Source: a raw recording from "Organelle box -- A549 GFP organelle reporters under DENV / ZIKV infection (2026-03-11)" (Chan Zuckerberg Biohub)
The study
Live human lung adenocarcinoma A549 cells, each well carrying one GFP-tagged organelle marker, were imaged in 3D every 6 h on a spinning-disk confocal, in two uninfected wells, one dengue and one Zika well per marker. The collection allows organelles to be compared across these conditions.

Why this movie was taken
It is one of 9 fields of dengue well C6 with the Golgi marker; nobody chose it for what it shows. Left: GFP-tagged GOLGA2 (Golgi apparatus), maximum projection that may not span the whole cell depth, gamma 0.7, brightest parts can saturate. Right: label-free phase reconstructed from brightfield, one plane. Only 4 frames, at 0, 6, 12 and 18 h after the first; filming began a few hours after virus was added, exact delay and dose not given. 0.353 µm per pixel, each panel about 210 µm wide. No channel reports which cells are infected. Cells can move, divide or detach unseen between frames. No bleaching, drift or focus correction. Contrast is fixed across the movies of this marker; fields of one well may overlap and are not independent replicates.

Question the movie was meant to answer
Do the Golgi marker's distribution and brightness, and the cells' shape and number, change over 18 h in the dengue well, and does any change differ from uninfected or Zika wells?

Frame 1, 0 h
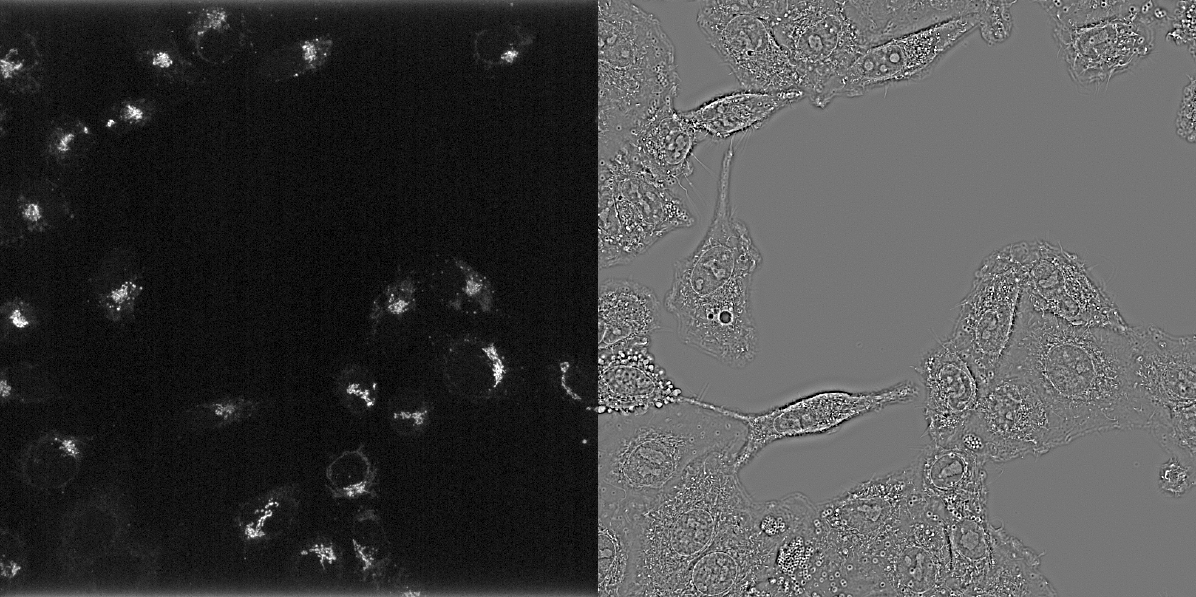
These A549 lung epithelial cells carry GFP on GOLGA2 (GM130), a matrix protein on the cytoplasmic face of the cis-Golgi. In mammalian cells it helps tether vesicles arriving from the ER and supports the linking of stacks into a ribbon, which dynein-driven transport along microtubules gathers near the centrosome. Dengue depends on this route: from other work, it replicates and buds at ER membranes, and its particles then pass through the Golgi, where glycans are trimmed and furin cleaves prM [PMC8648732]. The experiment asks whether that load, or the cell's response to it, changes the Golgi or the cells over 18 h.

At this first time point most cells keep a compact Golgi beside the nucleus, as a tight cluster or, in one large spread cell, a ribbon curved along the nuclear edge. A few look looser, with scattered puncta, within the range of uninfected cells. Some also show a faint halo around the nucleus, clearest in one small cell; it lies just outside the nuclear outline, among crowded perinuclear organelles, so it is probably tagged protein in the ER or autofluorescence rather than nuclear envelope. The cells form flat, adherent islands around open substrate, with several elongated cells at the edges and one cell ringed by round surface blebs. Virus is already present, so this is no pre-infection baseline, and nothing identifies infected cells.

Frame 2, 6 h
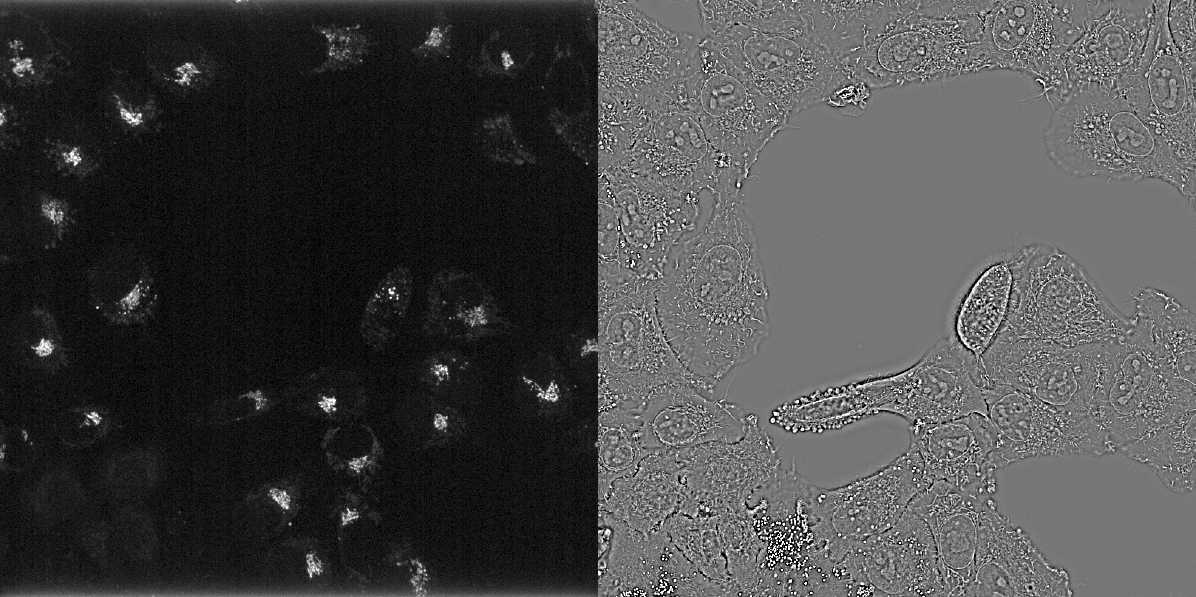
Most cells keep their Golgi gathered beside the nucleus, so the field shows no general Golgi dispersal at 6 h. The island cells are crawling and spreading, raising their cover of the substrate from about 57% to 70%. The tailed cell on the left has flattened into a broad sheet, and cells now fill more of the upper right margin. One of these has no Golgi cluster; its faint GFP sits on round vesicles beside the nucleus, so it may be tagged protein in lysosomes or autofluorescence rather than a dispersed Golgi.

Two edge cells stand out. A thick, oval cell holds GOLGA2 in a few bright blobs within a faint haze. In other cells, CDK1 phosphorylation of GM130 at mitotic entry helps break up the Golgi [PMC6754406], so it may be entering or leaving division, but its elongated shape and the lack of visible chromosomes leave retraction, stress or infection possible. A spindle-shaped cell bordering the gap is now fringed with blebs, a sign that its cortex is contracting, yet its nuclear outline is intact and its Golgi still gathered.

The large cell's curved ribbon is gone, and compact Golgi clusters occupy that area; reshaping, movement or an unseen division could explain this. The small cell's perinuclear halo persists, so it is not a passing state.

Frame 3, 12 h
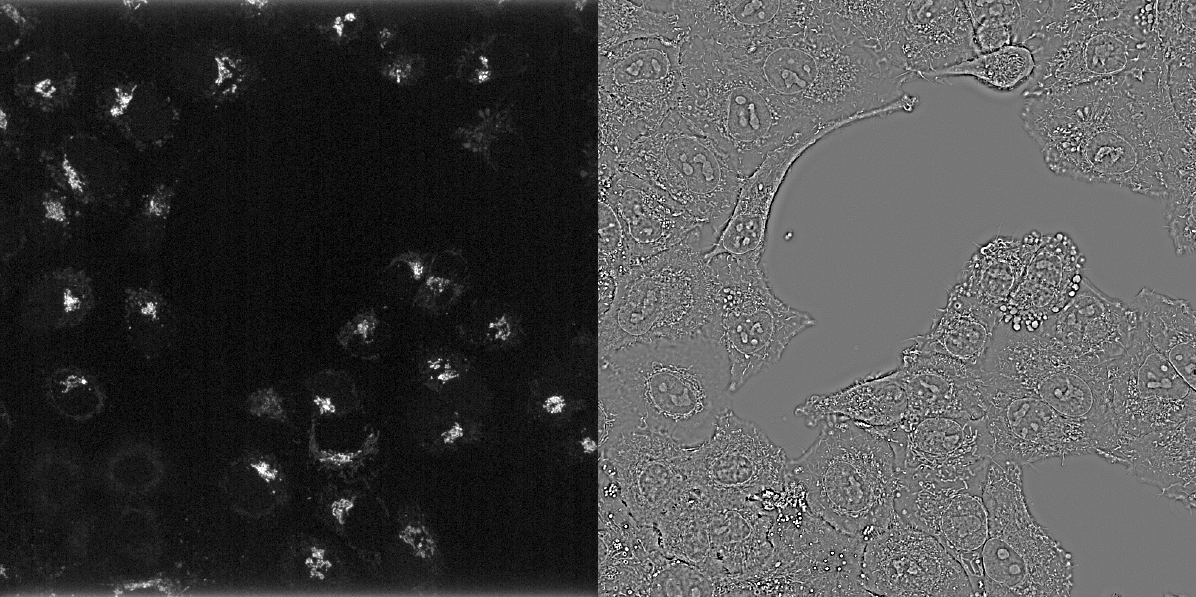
Most cells keep a bright GOLGA2 cluster beside the nucleus, so dengue exposure has still not produced general Golgi dispersal. The flat cell near the upper right margin still shows only faint signal on its vesicles.

Where the oval cell and its flat neighbour lay, there are now four cells, each with its own gathered GOLGA2, including a close pair ringed by round blebs. At least one division would explain this and would fit the oval cell having been near mitosis, since in other cells GM130 is dephosphorylated late in division and Golgi fragments reassemble in each daughter. Which cell gave rise to the pair cannot be told, and crawling neighbours could have supplied some of the four. Blebs fit daughters respreading, and a similar blebbed pair appears in an uninfected well, though stress could also cause them.

The broad sheet on the left has likewise given way to two narrower cells, each with a separate Golgi, probably by division or rearrangement. One extends a long process along the gap, so the edge is still remodelling. The spindle-shaped edge cell has lost most of its blebs and now holds a dimmer, looser Golgi, so its blebbing was not terminal. The small cell's Golgi curves under its nucleus; in other human cells the ribbon extends along the nucleus as the cell cycle advances [PMC7290758], so this need not be damage.

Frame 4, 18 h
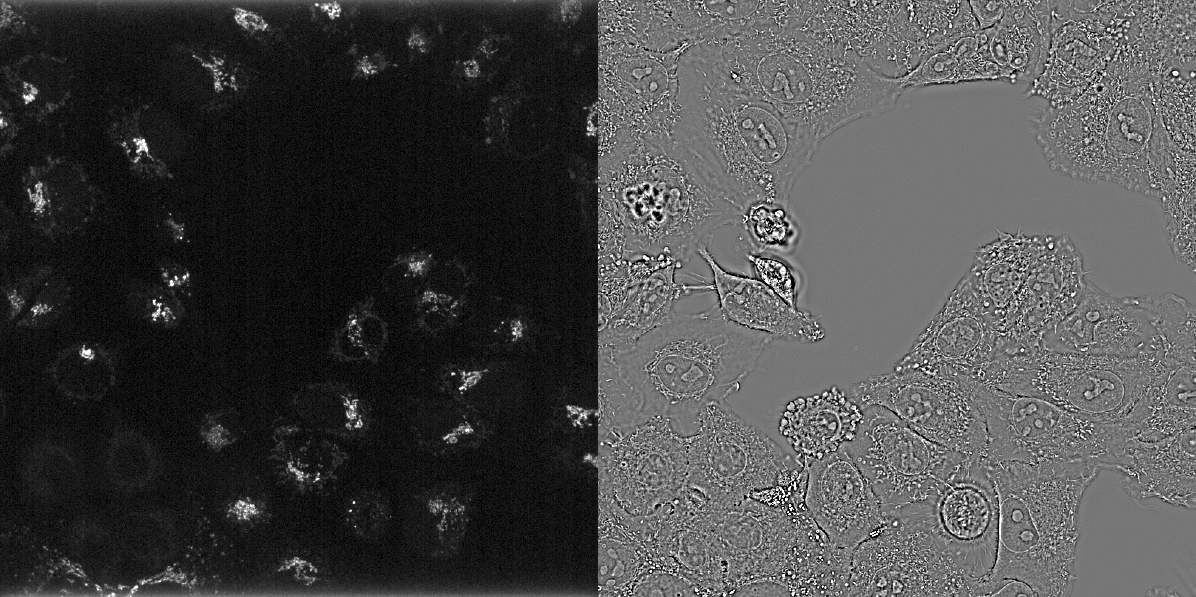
Most cells still keep GOLGA2 gathered beside the nucleus at 18 h, so this field shows no general Golgi dispersal, but individual cells are now rounding or shrinking. In the lower island one cell is smoothly round, with a few GOLGA2 puncta in faint haze where a compact cluster lay at 12 h. This fits mitotic Golgi breakdown, and an uninfected well holds a cell of nearly identical appearance, though no chromosomes are resolved.

Death is likelier at the gap. The long-process cell is gone, and two small, dense bodies with GOLGA2 in puncta or coarse blobs lie nearby; one may be its remains, the other's origin is unknown. The narrow cell beside them has pulled in, its Golgi now broken into coarse blobs. Another edge cell, probably the one that blebbed at 6 h, has rounded and blebbed again, but its nuclear outline is intact and its Golgi more gathered than at 12 h, so it need not be dying.

The blebbed pair has flattened and lost most of its blebs, favouring respreading cells over early death. The small cell's Golgi has loosened into an arc with scattered puncta over its nucleus, while its neighbour above keeps a compact one. At the lower margin GOLGA2 runs in long arcs with scattered puncta in cells partly out of view. Without an infection marker, none of this can be assigned to dengue.

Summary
GOLGA2 marks the cis-Golgi, which microtubule transport gathers beside the nucleus and which dispersal, division or stress can break up. Dengue particles mature through this organelle. From 0 to 18 h most A549 cells kept a compact Golgi or ribbon, while single cells changed its shape. The islands spread, covering about 57% of the field at 0 h and 79% at 18 h, with almost no gain after 12 h. A thick oval cell with blob-like GOLGA2 and its flat neighbour at 6 h were followed at 12 h by four cells with gathered Golgi, including a blebbed pair that lay flat by 18 h. This favours division and respreading, although parentage is unresolved. An edge cell blebbed at 6 h, smoothed by 12 h and was probably the one rounded and blebbed at 18 h. By 18 h another cell was smoothly round with GOLGA2 puncta in haze, possibly in mitosis, and two small dense bodies lay near where the long-process cell had been, probably from shrinkage or death. Most cells stayed attached.

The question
This movie answers the question only partly. GOLGA2 did not disperse generally: the typical Golgi cluster had a radius of about 2.6 µm at 0 h and 2.8 µm at 18 h, no consistent change. Signal per cluster fell by about a fifth, within the 9–26% fall seen in three uninfected fields. At 18 h the clusters in this and another field of the dengue well were slightly wider than in those uninfected fields (2.1–2.3 µm) or a Zika field (2.1 µm), but uninfected cells were as wide at 0 h (2.5–2.9 µm), and in this field the gap depends on how a cluster is defined. Cell shape changed by spreading and probable division, which also occurred in uninfected fields, as did smooth rounding and blebbed pairs. Cell-sized, dense, lobed clumps appeared by 12–18 h in both dengue fields and the Zika field but in none of the three uninfected ones; that hints at more death, but so few fields, not independent within a well, cannot establish it. Infected cells are unidentified, the first frame is not a pre-infection baseline, and movement across the borders prevents reliable counts. A later Golgi effect remains possible: in other cell lines GM130 was diffuse 48 h after dengue or Zika infection [PMC8648732].

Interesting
1. Blebbing may be reversible here. An edge cell was fringed with blebs at 6 h, mostly smooth at 12 h and rounded with blebs at 18 h, while its nuclear outline stayed visible and its Golgi gathered again. Blebs may therefore report contraction rather than death. Confidence is moderate, because identity was followed across 6 h gaps; frequent imaging with a viability dye and later dengue E or NS3 staining would test it.

2. Some cells never show a Golgi cluster. Several at the lower left have only perinuclear haze from 0 to 18 h, and the flat upper right cell has faint signal on vesicles visible in phase. Cells with haze alone also occur in uninfected wells, so low expression or autofluorescence is likelier than infection-induced dispersal. An antibody to GM130, a lysosome dye and untagged cells would separate these.

3. At 18 h a flat cell on the left carries a clump of dense bodies while keeping its Golgi. It may have engulfed a dying neighbour, or debris may simply lie on top. Confidence is low; 3D membrane imaging with a lysosome dye and caspase reporter would tell.

